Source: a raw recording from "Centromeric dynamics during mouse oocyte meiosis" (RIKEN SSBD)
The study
The collection holds confocal time-lapses of mouse oocytes in meiosis, on SUMO, PIAS ligases, Sgo2 and PP2A at centromeres, and on centromeric cohesion.

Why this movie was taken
It is one of several recordings of oocytes expressing dominant-negative PIAS tethered to kinetochores. Here the fusion is mNeonGreen-PIAS(dn)-Rec8f-CENP-C, whose Rec8 fragment is, by its name, cleavable; sister recordings use a non-cleavable version, Rec8f(nc). It was not chosen for what it shows and may be uneventful. Left panel: fluorescence, a maximum projection of 10 planes 2.6 µm apart; green is mNeonGreen on the fusion, magenta is H2B-mCherry (chromosomes). Right panel: transmitted light, middle plane only. Field 30 µm, 0.119 µm per pixel. 147 frames about 6.02 min apart, 0 to 879 min; the stage at the first frame is not recorded. One frame is missing and black. Jumps of the whole field are probably the microscope re-centring. Images are smoothed, gamma 0.8, with fixed contrast per channel, so a weak channel can show mostly background; bleaching is uncorrected. Depth is lost in the projection.
Question the movie can be used to ask: how do the chromosomes and the green fusion signal behave over time in this oocyte?

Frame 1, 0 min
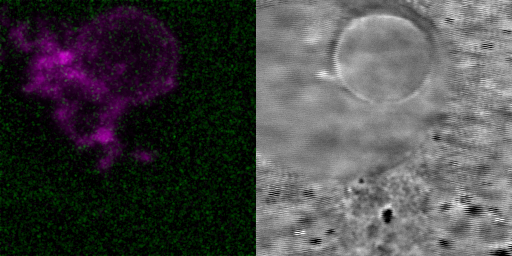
This is a fully grown mouse oocyte, apparently still arrested in prophase of meiosis I with its nucleus (germinal vesicle) intact. In transmitted light, smooth nucleoplasm stops at a border with the granular cytoplasm, and it holds a nucleolus about 11 µm across. H2B-mCherry shows chromatin as a thin shell around that nucleolus, joined to brighter clumps and strands, with a smaller loop that may wrap a second nucleolus-like body outside the middle plane. No individual bivalents can be made out. Such perinucleolar chromatin is typical of oocytes nearing competence to resume meiosis.

Normally, release from arrest activates CDK1, the nuclear envelope breaks down, bivalents condense, and a spindle aligns them over several hours. Separase then cleaves Rec8 cohesin on chromosome arms, separating homologues and allowing polar body extrusion, while Sgo2-PP2A protects centromeric Rec8 until meiosis II.

The fusion uses CENP-C to bring dominant-negative PIAS to kinetochores, presumably to disturb local SUMOylation. Its Rec8 fragment should let separase cut PIAS and mNeonGreen away from CENP-C, so loss of kinetochore signal could report cleavage. For now mNeonGreen forms no centromeric foci, and its weak diffuse signal is about half as strong inside the nucleus as in the cytoplasm. The fusion is therefore probably already made but kept out of the nucleus, although autofluorescence may supply part of the cytoplasmic signal.

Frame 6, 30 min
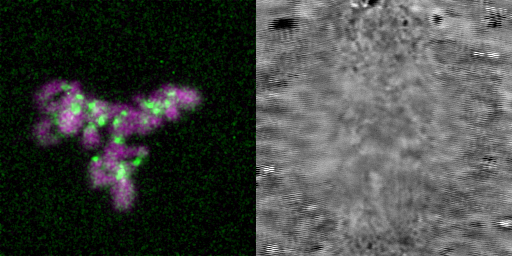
The oocyte has resumed meiosis. Its nucleolus and the clear nuclear border are largely gone by 6 min, and by 30 min only diffuse, mildly textured cytoplasm surrounds the chromosomes. The projected H2B-mCherry also loses its perinucleolar shell, so a focus shift alone cannot explain this. The oocyte was therefore on the brink of nuclear envelope breakdown at 0 min, rather than stably arrested. CDK1 activation probably drives the disassembly, while condensin compacts the chromatin into a thick, three-armed cluster in which individual bivalents are only starting to show.

mNeonGreen foci emerge on the chromatin by 12 min and become brighter and more discrete through 30 min, as expected if the fusion loads onto centromeres through CENP-C. A weaker mNeonGreen coat also spreads over the chromosomes between the foci and strengthens up to 30 min, while the cytoplasmic signal drops by about a fifth. The best explanation is that a pre-made cytoplasmic pool reaches the chromosomes once the envelope opens, with excess fusion binding chromatin more loosely. Sister oocytes that break down later, at up to about 80 min, also gain foci only then, which argues against ongoing synthesis setting the onset; tighter binding under CDK1 could still contribute. The signal is accumulating, with no sign of Rec8 cleavage.

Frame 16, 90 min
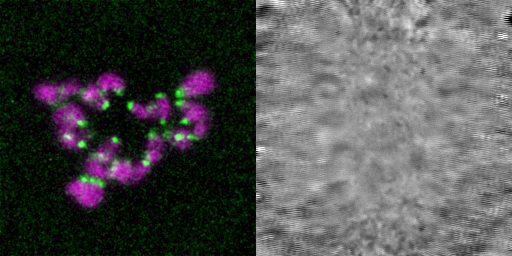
Bivalents are condensing, resolving from one another and spreading outward, as expected in early prometaphase I. The chromatin breaks into compact, separable bodies from about 42 min. Between 60 and 90 min its three-armed arrangement opens into an irregular ring around a chromosome-free centre, although some clumps still hold several bivalents.

Many mNeonGreen foci now sit on the inward side of this ring, most clearly in a row along one large clump, while the bulk of the H2B-mCherry lies outside them. This fits telocentric mouse chromosomes, with kinetochores at the chromosome ends. In other mouse oocytes, a growing microtubule ball pushes chromosomes outward and organises a belt with kinetochores inward and arms outward. The same is probably happening here, but microtubules are unlabelled, transmitted light resolves no spindle, and the projection cannot distinguish a ring from a shell.

The fusion is also sorting itself: its diffuse coat over the chromosomes peaks at 30-36 min and falls to less than half of that by 90 min, while the foci stay discrete and bright. Loosely bound fusion probably leaves the arms, or is diluted as chromosomes spread, and the kinetochore pool remains. The drop in total signal is therefore no evidence of separase cleavage, and homologues have not separated.

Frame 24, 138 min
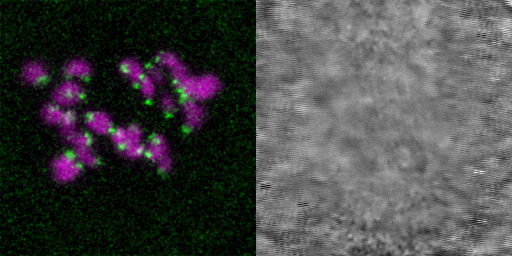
The oocyte is still in prometaphase I, and its bivalents are now separating from one another and reorienting, with no metaphase plate forming. By 108-120 min many are distinct bodies with dark gaps between them, although the large clumps at two edges of the group stay bulky and carry several foci each, so they probably still hold more than one bivalent.

Several elongated bodies carry mNeonGreen at both ends, clearest from 96 to 108 min. This is expected of a telocentric bivalent whose homologous kinetochores lie at opposite ends, with chiasmata and arm cohesion between them. Some may be under early tension, but their axes point in different directions, so they share no evident spindle axis.

The ring holds until about 120 min, then loses its regularity as bivalents regroup by 138 min and fewer foci face a common centre. Probably microtubules are shifting chromosomes as the spindle begins to organise, though tilt of the whole array could contribute. The foci persist on chromosomes, giving no sign of fusion cleavage.

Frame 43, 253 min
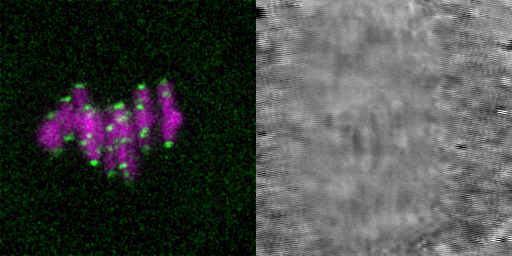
The oocyte has moved from scattered prometaphase to a rough metaphase I-like arrangement, as its bivalents apparently biorient on a shared spindle axis. They are still dispersed at 157 min, but by 175 min several have lengthened and turned roughly parallel. By 193 min most lie side by side in a band, many with mNeonGreen foci at opposite ends facing the two presumed poles. This is expected when microtubules pull homologous kinetochores apart while chiasmata and arm cohesion resist.

Alignment then slows. The band becomes more compact through 217-235 min, and outlying bivalents at its edges draw in by 253 min. The plate remains ragged, with bivalents staggered along the spindle axis and some foci within the mass, partly because of projection overlap. Kinetochore attachments are probably still being corrected; without a control, this cannot be attributed to dominant-negative PIAS.

Foci persist and homologues have not separated, so separase activation is not evident.

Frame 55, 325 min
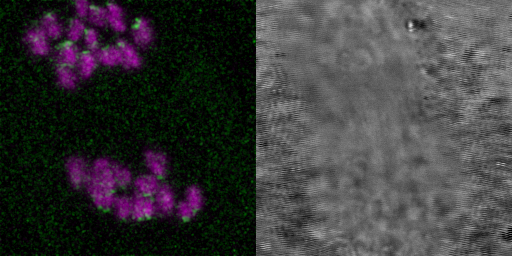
The oocyte has entered anaphase I: the chromosomes are still one broad plate at 319 min, and by 325 min they have split into two masses at least 18 µm apart, with no obvious chromatin left between them. The rapid, collective split is best explained by APC/C activation and separase cleavage of arm Rec8, releasing homologues to opposite poles.

Until then the metaphase alignment did not tighten. From 265 min individual bodies projected poleward with mNeonGreen at their tips, and by 313 min foci lay both at the outer ends and in the midzone, as if bivalents were staggered in tiers. Some projecting bodies could be prematurely separated homologues, but overlap prevents tracing them. Anaphase came about 5.3 h after nuclear breakdown, against about 8 h in another mouse study (PMC12436617) and roughly 5.5-8 h in five sister recordings. Weak checkpoint restraint is possible, but oocytes without the fusion are needed to test it.

mNeonGreen foci remain on both masses, though fainter. The decline began by 301-313 min, H2B-mCherry also dims as the masses move apart, and a sister oocyte with the non-cleavable fusion shows a similar drop. The fading therefore gives no specific sign of fusion cleavage; focus depth and bleaching are enough to explain much of it.

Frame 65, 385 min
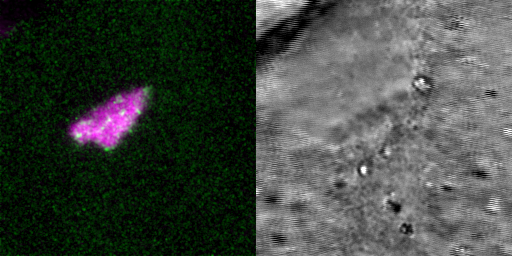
The oocyte completes anaphase I and appears to extrude its first polar body, keeping one chromosome set. By 331 min the departing homologues are at least 27 µm away and already lie outside the cortical edge seen in the middle plane; at 367 min chromatin again lies beyond that edge, most likely in the polar body, though the furrow itself is not seen. At 337 min the retained set is a crescent concave toward the departing homologues, with mNeonGreen foci leading on its convex, poleward side, as expected when microtubules pull kinetochores first and arms trail. It compacts into a dense mass by 355 min, its H2B-mCherry brightening as chromosomes stack together. The organelle-poor zone between retained chromosomes and cortex is probably remaining spindle.

By 385 min the mass is straighter, with foci spread across it rather than mainly poleward, perhaps as tension relaxes or the spindle reorganises toward meiosis II.

The foci stay discrete and recover some brightness as the mass compacts, so a good part of the fusion is still at kinetochores after separase has acted on the arms. Local Sgo2-PP2A protection, incomplete cleavage or reloading of new fusion could explain this.

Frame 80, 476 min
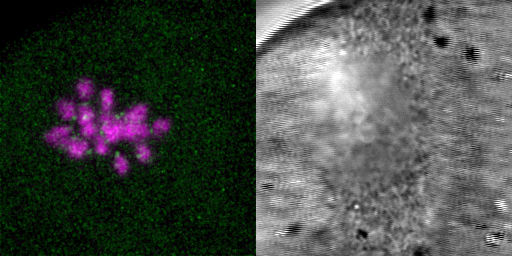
The oocyte has passed directly into meiosis II: its retained chromosomes stay condensed and disperse without re-forming a nucleus, as expected when CDK1 activity rises again after anaphase I. The set is still a compact crescent at 397 min, opens into arms by 415 min and resolves into separate bodies by 433-446 min. At least 15 or so can be made out at 446 min. That is compatible with 20 sister-chromatid pairs, but overlap prevents a count, so some single chromatids cannot be excluded.

Several mNeonGreen foci lie at the inward ends of these bodies, with arms pointing outward, resembling prometaphase I. Probably a reorganising spindle is pushing arms out while gathering kinetochores, within the organelle-poor cytoplasm around them. From 458 to 476 min the group narrows into a looser band, perhaps early congression, without a plate.

The foci are sparser and fainter than at 397 min, though still present. H2B-mCherry brightness drops by almost half over the same period as the stacked chromosomes spread out, so loss of overlap probably explains part of the change. Bleaching and fusion loss may add to it, and cleavage remains unproven.

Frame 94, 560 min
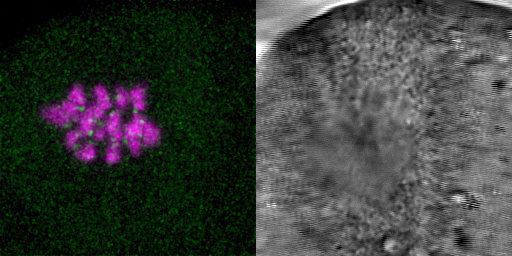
The oocyte remains in meiosis II with condensed, separate chromosomes that keep rearranging without settling into a tight plate. They space out at 488 min, gather into a denser cluster by 518 min and spread again by 530-548 min. Through this the group keeps a loose, elongated outline of roughly 13 by 8 µm, and at 560 min it is about as extended as at 476 min. The early narrowing therefore holds but goes no further, which suggests continuing microtubule forces on incompletely stabilised attachments.

By 560 min many arms point outward on two sides, with mNeonGreen foci mainly between them, in the interior. An organelle-poor zone persists around the group and probably contains the spindle. The arrangement could be a prolonged prometaphase II belt or a metaphase plate seen obliquely or face-on. Premature sister separation could also prevent biorientation, but chromatid pairing cannot be resolved.

No collective anaphase II split occurs. Foci remain faint but detectable, so the apparent decline has not progressed to complete fusion loss; there is no clear new wave of cleavage.

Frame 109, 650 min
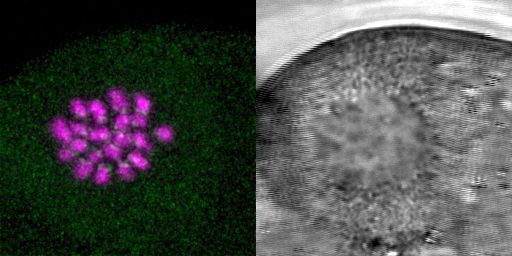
The oocyte stays in meiosis II, and its chromosomes now spread into a rounder, more evenly spaced array, with no anaphase split. They begin as an irregular cluster. One chromosome lies apart on the cortical side at 578 min but no longer does so at 590 min, and another sits outside the group at 650 min. Such excursions suggest that some attachments are still unstable.

By 620-650 min dark, chromosome-sized patches lie across the organelle-poor zone in the middle plane. This favours a flat plate viewed along the spindle axis over a hollow prometaphase shell, so my earlier statement that no plate forms may partly reflect viewing angle. Depth is not resolved, however, and a loose belt remains possible.

About 20 bodies can be made out at 650 min, as expected for 20 sister pairs. That argues against wholesale sister separation, though overlap could hide some single chromatids.

Faint mNeonGreen foci still lie mostly between chromosomes, especially at 590-602 min, and look weaker at 650 min. Without an anaphase trigger, bleaching or turnover explains this as well as cleavage does.

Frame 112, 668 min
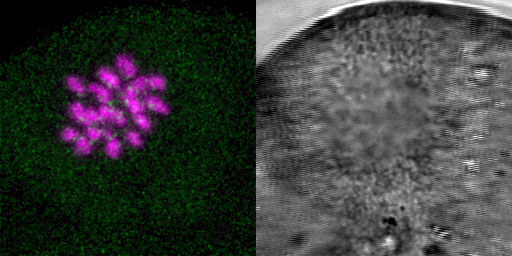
The oocyte remains in meiosis II with its chromosomes still jostling in a broad, roughly round array and no anaphase split. The chromosome lying apart at 650 min has close neighbours again by 656 min, so it was probably still under spindle control rather than lost. Others shift between frames, and by 668 min several interior bodies lie closer together while the rim stays spread, with one chromosome projecting toward the cortex.

Many rim chromosomes point outward, and some carry mNeonGreen at their inner ends, clearest at 662 min. Telocentric chromosomes would look like this if microtubules held their kinetochores within the spindle while arms splayed out. This fits a metaphase plate seen end-on, but also a prometaphase belt. The organelle-poor zone persists around them.

About 20 bodies remain distinguishable, with no sign of wholesale sister separation. The faint foci are still detectable, so the weaker look at 650 min did not mark the start of rapid fusion loss.

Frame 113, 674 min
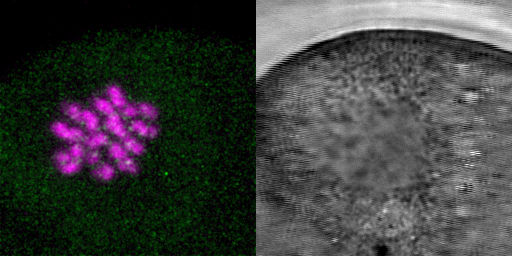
The oocyte stays in meiosis II, and its chromosomes make only small local moves within the same broad array. The cortex and chromosomes shift together, so this is mostly the field re-centring rather than spindle migration. Relative to their neighbours, the chromosome that projected toward the cortex sits closer to the group, and three bodies at the opposite rim have drawn into a tight cluster, while the interior looks a little more open. Such short, uncoordinated shifts fit microtubules still adjusting individual attachments, although tilt of the spindle could also change projected spacing.

Dark, chromosome-sized patches again lie across the organelle-poor zone in the middle plane, which continues to favour a plate seen nearly end-on without excluding a loose belt. The chromosomes show no collective separation or obvious rise in number that would indicate sister separation. Faint mNeonGreen foci remain on or beside several chromosomes, so some fusion is still at kinetochores and no cleavage step is evident.

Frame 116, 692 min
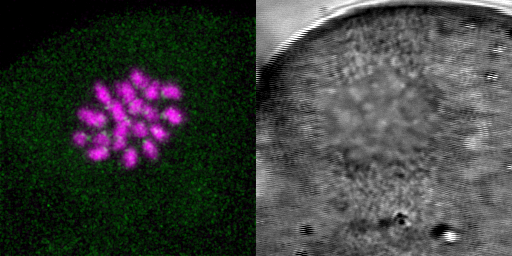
The oocyte remains in meiosis II, and its chromosomes settle into a clearer rosette without any anaphase split. By 680 min the tight rim cluster has opened and most peripheral chromosomes point radially outward; this order largely holds at 686 min. By 692 min some interior bodies draw into a line while the rim stays splayed, so local adjustment continues within a fairly stable array. Probably microtubules hold the kinetochores in the spindle while the arms lie free at its edge.

Chromosome-sized patches across the organelle-poor zone switch together from dark to light and back between frames, presumably with small focus shifts. A thin layer of chromosomes would do this, which strengthens the case for a metaphase II plate seen nearly end-on, although depth is still unresolved.

About 20 bodies remain, giving no sign of widespread sister separation. Faint mNeonGreen foci persist between interior chromosomes and at the inner ends of several rim ones, clearest at 680-686 min, so some fusion is still at kinetochores.

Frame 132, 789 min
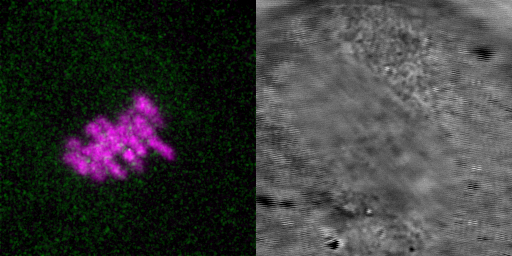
The oocyte remains in meiosis II, and its metaphase plate appears to have turned from nearly end-on to an oblique view. The rosette is still broad at 716 min; at 722 min many chromosomes lean the same way, and by 728 min they form a slanted band, so the change takes only minutes. The band stays about 12 µm long, close to the rosette's longer diameter, but its depth falls from about 9.5-10 to 7.5-8 µm, as a partly tilted disc would. The organelle-poor zone becomes elongated across it, probably outlining the spindle. This strengthens the plate interpretation over a hollow belt, though some real congression may contribute. The whole oocyte rolling, or the spindle rotating within it, could produce the turn.

The plate stays ragged, with one chromosome projecting along the presumed spindle axis at 789 min, perhaps incompletely aligned. Sister chromatids have not separated collectively, consistent with metaphase II arrest. Faint mNeonGreen foci lie mostly within the band. The diffuse cytoplasmic signal falls by about a third during the turn as well, so weaker foci now probably reflect depth or bleaching at least as much as fusion loss.

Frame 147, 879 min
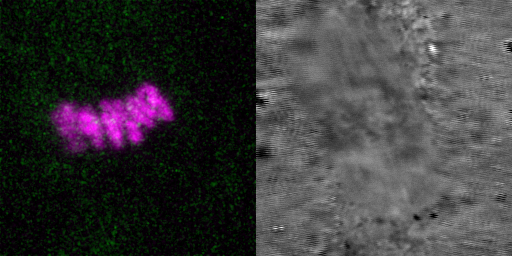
The oocyte holds its metaphase II arrest and its plate becomes tidier, with no anaphase II by the last frame. Chromosomes stay staggered at 807-831 min: one projects along the presumed spindle axis and another stands off one end of the plate. By 867-879 min both have merged into the band, now about 13 µm long and 6-7 µm deep, so stragglers have probably congressed, although a more edge-on view would also narrow it. The organelle-poor zone extends on both sides of the plate, which supports the side-on reading. The plate also swings within the field, so spindle or oocyte is still rotating.

Such a hold is expected while Emi2 restrains APC/C until fertilisation, leaving separase inactive and centromeric Rec8 intact.

Only a few faint mNeonGreen specks remain above background within the band. The fusion signal is thus much weaker than in meiosis I, but with gradual fading, bleaching and persistence through anaphase I, this movie cannot attribute the loss to Rec8 cleavage. A sister oocyte with the non-cleavable fusion also kept only about half of its focus brightness across anaphase I.

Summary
This mouse oocyte completed meiosis I and stopped in an apparent metaphase II arrest. Its germinal vesicle was intact at 0 min and broke down by about 6 min, presumably through CDK1 activation. Chromatin condensed into bivalents that formed an irregular ring by 90 min. By 193-253 min the bivalents lay side by side with mNeonGreen at opposite ends, as expected when microtubules pull homologous kinetochores apart while chiasmata and arm cohesion resist.

Homologues separated between 319 and 325 min, probably because APC/C-activated separase cleaved arm Rec8. At 331-367 min one set lay beyond the cortical edge, apparently in a polar body. The retained chromosomes stayed condensed and individualised by 433-446 min without re-forming a nucleus. They shifted repeatedly, made a rosette of about 20 bodies by 650-692 min, probably a plate seen nearly end-on, turned into a slanted band at 722-728 min, and appeared as a tidier side-on plate by 867-879 min. No anaphase II occurred, as expected when Emi2 restrains APC/C and centromeric cohesion keeps sisters paired.

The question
The movie answers this partly. Chromosome behaviour is clear: breakdown at 0-6 min, a ragged metaphase I-like plate at 253 min, separation at 319-325 min, and condensed chromosomes without anaphase II to 879 min. The fusion signal is low in the intact nucleus and appears on chromatin by 12 min. It forms bright kinetochore-like foci plus a diffuse chromosome coat that peaks at 30-36 min and largely clears by about 126 min. The foci hold until about 200 min, fade slowly, then faster from about 300 min, and keep roughly half their brightness after anaphase I. They are sparse at 476 min, faint at 674 min, and only a few specks remain above background at 879 min. One non-cleavable sister oocyte lost a similar fraction across anaphase I, so the loss here is not specific evidence of cleavage. Bleaching, depth, turnover and partial separase cleavage all remain possible. Without oocytes lacking the fusion, no effect of dominant-negative PIAS can be shown.

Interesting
1. Anaphase I began about 5.3 h after nuclear breakdown, from a staggered plate. This was the earliest of six oocytes with this fusion (about 5.5-8 h in the others, cleavable and non-cleavable) and earlier than the roughly 8 h of another mouse study (PMC12436617). The spindle checkpoint may have been weak or already satisfied despite imperfect alignment. Timing is certain, but its abnormality is not. Compare PIAS-free fusions and uninjected oocytes, with Mad2 imaging, securin degradation and reversine.

2. Fusion foci appeared within minutes of nuclear breakdown. Nuclear exclusion beforehand, and the same coupling in sister oocytes that broke down at other times, favour a pre-made cytoplasmic pool gaining access to centromeres; CDK1 may also strengthen CENP-C binding. I am confident of the onset and fairly confident of entry. The transient coat may be excess fusion on chromatin. Block translation before release, add a nuclear localisation signal, and use CENP-C phosphosite mutants.

3. Meiosis II chromosomes rearranged for hours, and the apparent plate later turned side-on with few stragglers. Attachments may mature slowly, or spindle or oocyte rotation may mainly have changed the view. I am moderately confident of the turn, but less so of late congression. Label microtubules and cortical actin, image with finer depth sampling, and assay cold-stable attachments.

